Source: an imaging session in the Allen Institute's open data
# A visual cortex neuron whose firing follows inputs that ignore moving stripes

One neuron in a mouse's primary visual cortex has a synapse that releases four crisp pulses of glutamate whenever stripes drift for two seconds in one particular direction. A second synapse does the same for another direction. From five such synapses, an observer can name the direction of motion on most trials. Yet the neuron that receives these messages fires no more during the stripes than between them.

The neuron is not silent. It tends to fire on brief volleys of input, led by a different set of synapses that care little about the stripes. Those synapses also become more active during four spontaneous episodes in which the cell fires eight times as often as in the surrounding minutes. In this cell, the inputs that best describe the stripes and the inputs that best predict the output are separate.

## The cell and the experiment

Excitatory neurons in the upper layers of visual cortex collect thousands of synapses from neighbouring cells, from layer 4, from the thalamus and from other cortical areas. Many of these neurons seem indifferent to standard stimuli: five published studies counted only 8–49% as responsive to gratings (Mesa, Waters and de Vries, eNeuro, 2021). A recording of output alone cannot say why. Such a cell might get no visual input, or plenty that is cancelled by inhibition, or a little that is lost among other signals.

Here input and output were watched together. The cell is a spiny, presumably pyramidal neuron about 140 µm below the surface, in upper layer 2/3 of a three-month-old male mouse. Its membrane carried iGluSnFR4f, a green glutamate sensor sensitive enough to report single vesicles (Aggarwal and colleagues, Nature Methods, 2025). A red calcium sensor, RCaMP3, reported firing at the cell body. A fast two-photon microscope followed the cell body and 140 release sites, called synapses below, at 200 samples per second for 24 minutes. The synapses lay on five dendritic trees, 18–104 µm from the cell body.

The mouse, head-fixed on a running disc, watched full-screen gratings drifting at two cycles per second, for two seconds each with one-second gaps. Eight directions and a blank were each shown 48 times. There was no task, and no record of running, pupil size or gaze is available. Signal sizes below are percentage changes in fluorescence. A "firing event" is a sudden calcium rise, probably one spike or a short burst.

## The cell body ignores the gratings

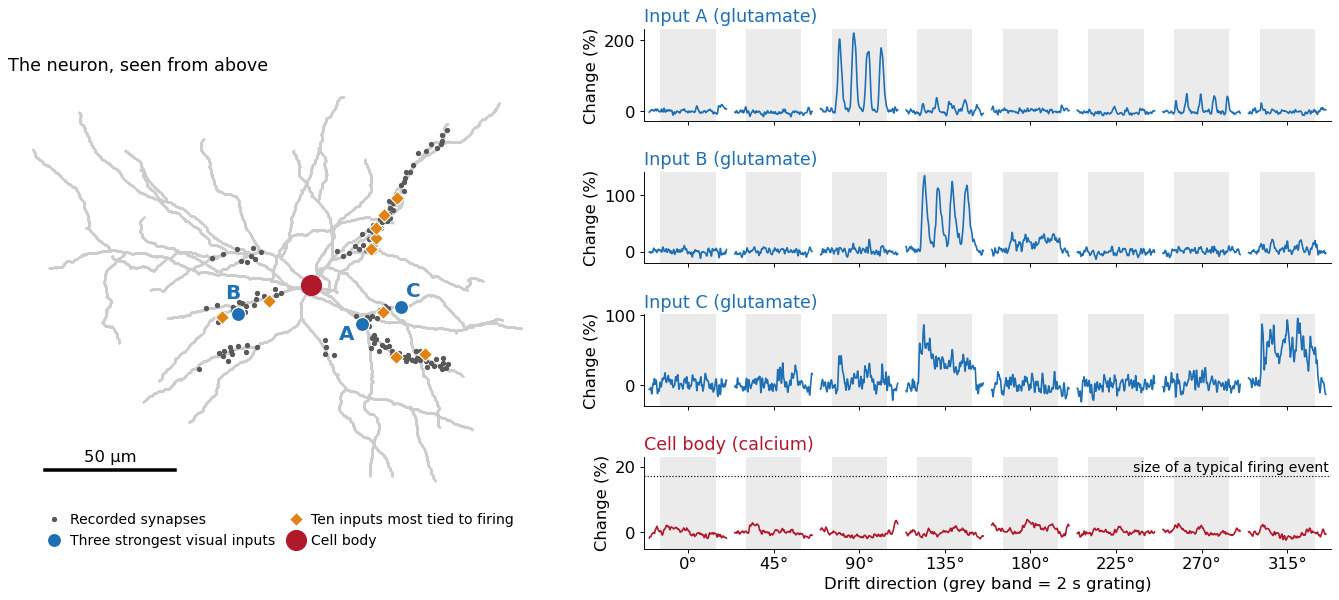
The neuron produced 290 firing events, about one every five seconds, with a typical size of 17%. It fired 0.20 times per second during gratings and 0.24 times per second otherwise. The ratio is 0.86, with a 95% interval of 0.68 to 1.10, which leaves room for mild suppression but hardly any for excitation. No direction was reliably preferred (p = 0.34 against shuffled directions).

The dendrites suggest why. Taken together, they received almost the same amount of glutamate whatever was on the screen. Large release events arrived at 0.296 per synapse per second during gratings and 0.295 otherwise. Averaged over all synapses, gratings raised the signal by only 0.7%, with no reliable difference between directions. Even that may be largely stray light from the screen, since it appeared with no neural delay and was greatest at the dimmest sites. Allowing for this, about a dozen synapses were excited by gratings and about half as many were suppressed, the two clearest losing 30% and 39% of their release rate.

On these branches, then, there is no sign of a large visual drive for inhibition to cancel. The cell might still respond to a smaller patch, a finer pattern or a different speed, since only one kind of grating was shown.

## A few synapses see very well

Only 17 of the 140 synapses (12%) detectably distinguished between directions in their average response, a count that varies from about 6 to 25 with the measure used. About three quarters showed no detectable response to gratings of any kind. These were working synapses: their median release rate, 0.23 events per second, matched that of the rest.

Three synapses, labelled A, B and C in the figure above, stood far above the others. Input A preferred one direction, responding with a mean rise of 68% against 8% for the opposite motion. Input B preferred a direction 45° away, with 57% against 6%. Both released in four pulses, one for each passing stripe. On its preferred direction, A exceeded the usual range of blank trials on 47 of 48 presentations, and B on all 48. The pulses of A kept their timing from trial to trial to about 30 ms.

Input C behaved differently. It responded to both directions of one orientation (57% and 37%), began about 60 ms after the grating appeared, and released steadily with little rhythm.

These are the signatures of the two classical kinds of visual cortical neuron. Simple cells fire when a stripe occupies the right part of their receptive field, and so follow each cycle. Complex cells respond to the orientation wherever the stripes are. Inputs A and B probably come from simple cells and C from a complex cell, although the parent neurons were not seen and a direction-selective thalamic axon could also pulse. A and C sit only 24 µm apart along the same dendritic tree, so one small stretch of dendrite receives both kinds of message.

These inputs are isolated points. Synapses within 3 µm of A or B showed at most 7% of their response, so neither belongs to a cluster of similarly strong inputs.

## Five synapses report direction as well as 140

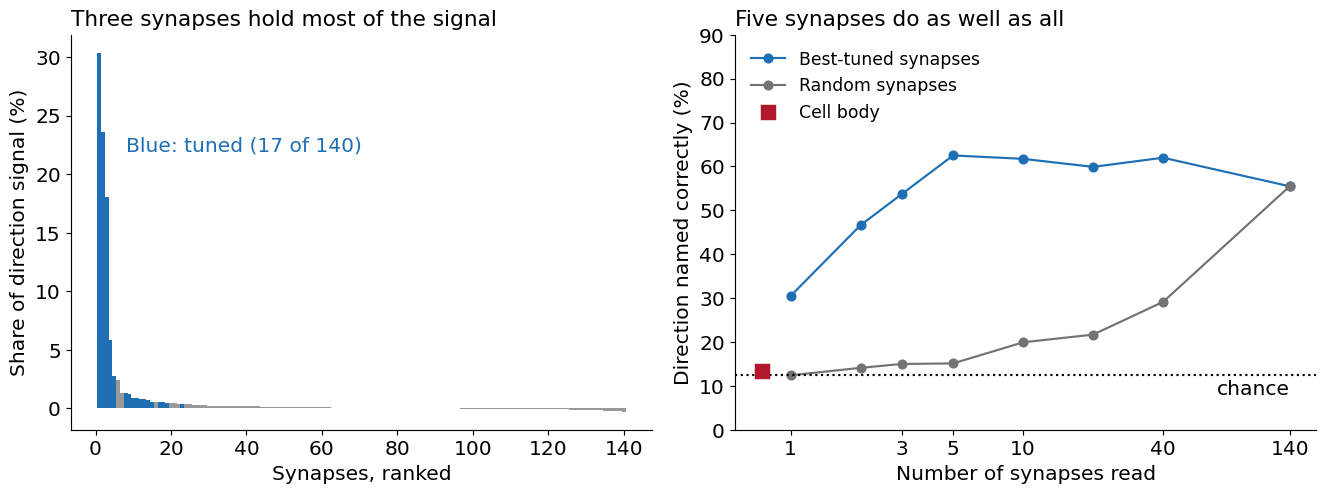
The three strong inputs held 72% of all the direction-dependent variation in glutamate. On trials not used to choose them, the best single synapse identified which of eight directions was shown 30% of the time, where chance is 12.5%. Three synapses reached 54% and five reached 63%. Adding more brought no gain, and all 140 together gave 55%, because the extra synapses added mostly noise.

Five synapses picked at random gave 15%. Without the best five, the remaining 135 gave 24%, so a faint signal is spread more widely. The summed glutamate of all synapses gave at most 17%, and the cell body gave 13%, no better than guessing.

Most of the information is thus lost by simple addition. The tuned inputs are few, and they disagree: the 17 preferred seven different directions among them. A neuron could become selective by giving one or two of them great weight. This neuron's output shows no sign that it does.

## Firing rides on a volley about 70 ms long

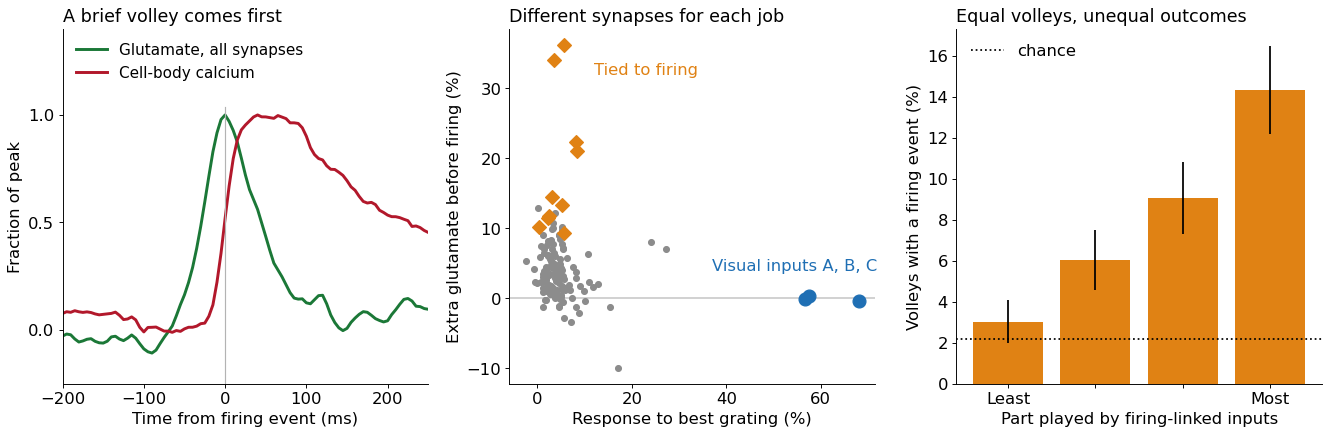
On average, glutamate rose across the dendrites just before a firing event. This volley was 74 ms wide at half its height, and its rise led the calcium rise by 29 ms (95% interval 25–34 ms). Both figures include the delays of the sensors, so the true volley is probably briefer and its lead over the spike shorter. It peaked at about 9% averaged over all synapses, against less than 1% during a grating. A tenth of a second before firing there was no build-up.

The volley was widely shared but thin. Sixty-one of the 140 synapses carried significantly more glutamate in the 50 ms before firing than at other moments nearby. On a typical occasion, however, only about six synapses gave a large release within 40 ms of the event, compared with three or four ordinarily. If the rest of the tree behaves alike, that small excess would amount to many additional inputs arriving together. About 40% of the rise remained at sites with no distinct release, and could be small releases or glutamate spreading from synapses on other cells.

The volley is unlikely to be an optical artefact. It appeared in both imaging planes, began before the calcium signal, and ended while calcium was still high, which leakage of red light into the green detector would not produce. The green fluorescence of the cell body, which would also register a movement of the brain, changed by only about 1%.

The likely mechanism is brief synchrony among the neurons that supply this cell. Paired recordings in living mice show that a single excitatory input has little effect on the firing of a layer 2/3 pyramidal neuron (Jouhanneau, Kremkow and Poulet, Nature Communications, 2018). Many must coincide. Here the pooled signal crossed a high threshold about 0.8 times per second, dozens of times more often than if the sites had been independent, and gratings barely changed that rate. The link to output was loose, however. Only 8% of these large volleys came with a detected firing event, and only about a quarter of firing events came with a volley so large.

## Which synapses join the volley matters

Some synapses took part far more faithfully than others. The leading one gave a large release around 23% of firing events, against 4% of comparison moments. The next two did so around 18% and 16%, against 6% and 4%. Each synapse's link to firing was similar in the earlier and later halves of the events (correlation 0.62).

The ten synapses most tied to firing had little or no direction tuning, as was true of most synapses. More tellingly, inputs A, B and C carried no extra glutamate before firing. When the leading synapse released, the cell fired on 9% of occasions, five times the chance level. When A, B or C released, it fired on 1.1–1.5%, which is chance. The separation is not absolute, since four of the weaker tuned synapses did join the volleys. As a group, though, tuned synapses contributed about half as much each as untuned ones, or less.

A few synapses were enough to signal the output, though imperfectly. Given the 50 ms leading into a calcium rise and a nearby moment without firing, the best synapse picked the right one 65% of the time in held-out data. Three reached 71% and twenty reached 74%, where guessing gives 50%. The plain sum of all 140 gave 69%, the 17 tuned synapses 55%, and 17 untuned ones picked at random about 62%. The warning was very short: just 25 ms earlier, the best synapses managed only about 60%.

The make-up of a volley also predicted its outcome. Among about a thousand large volleys, the quarter richest in firing-linked inputs coincided with firing 14% of the time. The quarter poorest in them, with the same total size, did so 3% of the time. The difference had the same sign in every quarter of the session. Among these large volleys, size itself mattered much less.

Position did not explain the privilege. The link to firing did not depend on distance from the cell body and did not differ between the five trees. Nor did the leaders supply most of the input: the top ten provided 28% of the extra glutamate before firing.

Two explanations remain open. These synapses may be unusually strong, which a glutamate sensor cannot reveal, because it reports transmitter and not the current that follows. Or their parent neurons may belong to a group that fires together with this cell, so that each visible synapse stands for many unseen ones. The breadth of the volley favours some part for the second explanation.

## Two kinds of spontaneous episode, and only one comes with firing

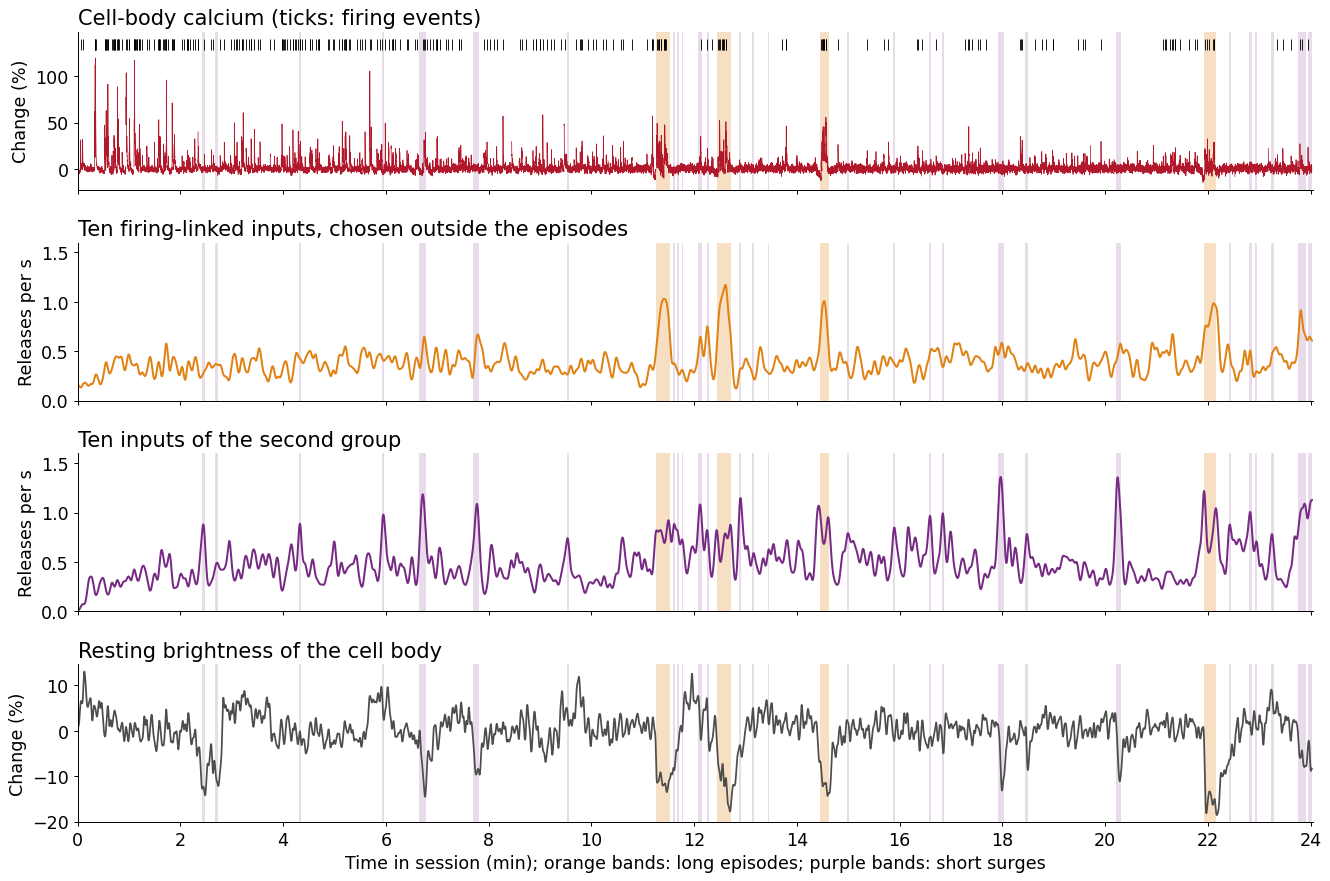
The inputs also changed over seconds, in two patterns. Four times, for 12–19 seconds each, one group of synapses switched into sustained activity. These episodes were recognised from the glutamate alone. During them the cell fired 0.64 times per second, against 0.08 in the minute on either side. Firing was raised in all four, whether or not a grating was showing. Yet they held only 13% of all firing events. In the first eleven minutes the cell fired 0.3 times per second with no such episode.

The episodes recruited the synapses that lead the brief volleys. Of the ten inputs most tied to firing outside the episodes, nine increased their release during them, and the group's rate roughly doubled, from about 0.4 to 0.8–0.9 events per second. The other synapses rose by about 20% or less. Across all 140 synapses the correspondence was looser (rank correlation 0.2–0.3), so it belongs mainly to the leaders.

A second group of synapses produced 28 shorter surges, typically lasting three or four seconds. Its ten main members more than doubled their release. The firing-linked inputs as a group rose only about as much as the average synapse, although three of them roughly doubled or tripled. Total release rose by about a quarter, much as in the long episodes. Yet the cell did not respond. It fired 0.11 times per second during these surges, only about ten events in all, and 0.17 in the surrounding time. Similar amounts of glutamate thus came with very different output. The identity of the synapses may be the reason, but so may inhibition or neuromodulation, which were invisible here.

Both patterns probably reflect the animal's behaviour. The cell body dimmed by about 11% in the long episodes, and smaller dimming, on average, followed the short surges by one to two seconds. A shift of the brain could cause this, as could changes in blood vessels, which are known to alter two-photon brightness (Yogesh and colleagues, eLife, 2025). Dimming does not explain the firing, because calcium events within the episodes were 21% in red and only 1% in green.

One guess is that the long episodes were bouts of running and the short surges were fidgets or brief arousals. Mouse visual cortex is known to respond differently to running and fidgeting (Ramadan and colleagues, eNeuro, 2022). Without a record of behaviour, that assignment cannot be tested.

## The previous stimulus leaves little trace

The two pulsing inputs hardly tired within a presentation. Input B gave 57% on the first cycle and 59% on the fourth, and A went from 68% to 62%. Input C declined by about a fifth in its better direction and two fifths in the other. No synapse showed a dependence on the preceding stimulus strong enough to stand out among 140 comparisons.

There was one suggestive exception. When the preferred grating followed motion in exactly the opposite direction, inputs A, B and C responded about 50% more strongly than on other trials. Such a boost would be expected if opposing motion signals inhibit each other and the opponent had just adapted. But it rests on 15 trials, was noticed after the fact, and was absent in the weaker tuned inputs, so it remains a lead.

The blank held a surprise of its own. Two sites 2 µm apart responded to its onset with rises of 20–30%, against 4–5% for the average grating and about 13% for their best. The simplest explanation is that the blank differed from the screen between trials, perhaps in brightness. If so, this cell receives visual input that these gratings only partly reveal.

## What this cell does and does not show

This is one neuron in one mouse, and the 140 sites are a small sample of its synapses, all near the cell body and all active enough to be found. Sites less than 2 µm apart partly shared their signals, so there may be somewhat fewer true synapses. Other labelled neurons lay nearby, and a site at the edge of an imaged branch, as input B is, could belong to one of them.

The red sensor faded by about 70%, and detected firing events fell from 131 in the first quarter of the session to 38 in the last, while glutamate release rates changed little. Single spikes were probably missed, especially late, but large events also became rare, so the cell may truly have slowed. Fading does not explain the indifference to gratings, because in the bright first quarter the cell fired 0.38 times per second during gratings and 0.42 otherwise.

Within those limits, the session gives one concrete account of an "unresponsive" neuron in visual cortex. Precise visual signals reach it, but through few synapses that do not agree. Its firing is tied most closely to another set of inputs, which become active together on their own schedule. Whether those inputs carry movement, arousal or some feature of the visual world that was never shown is the open question.

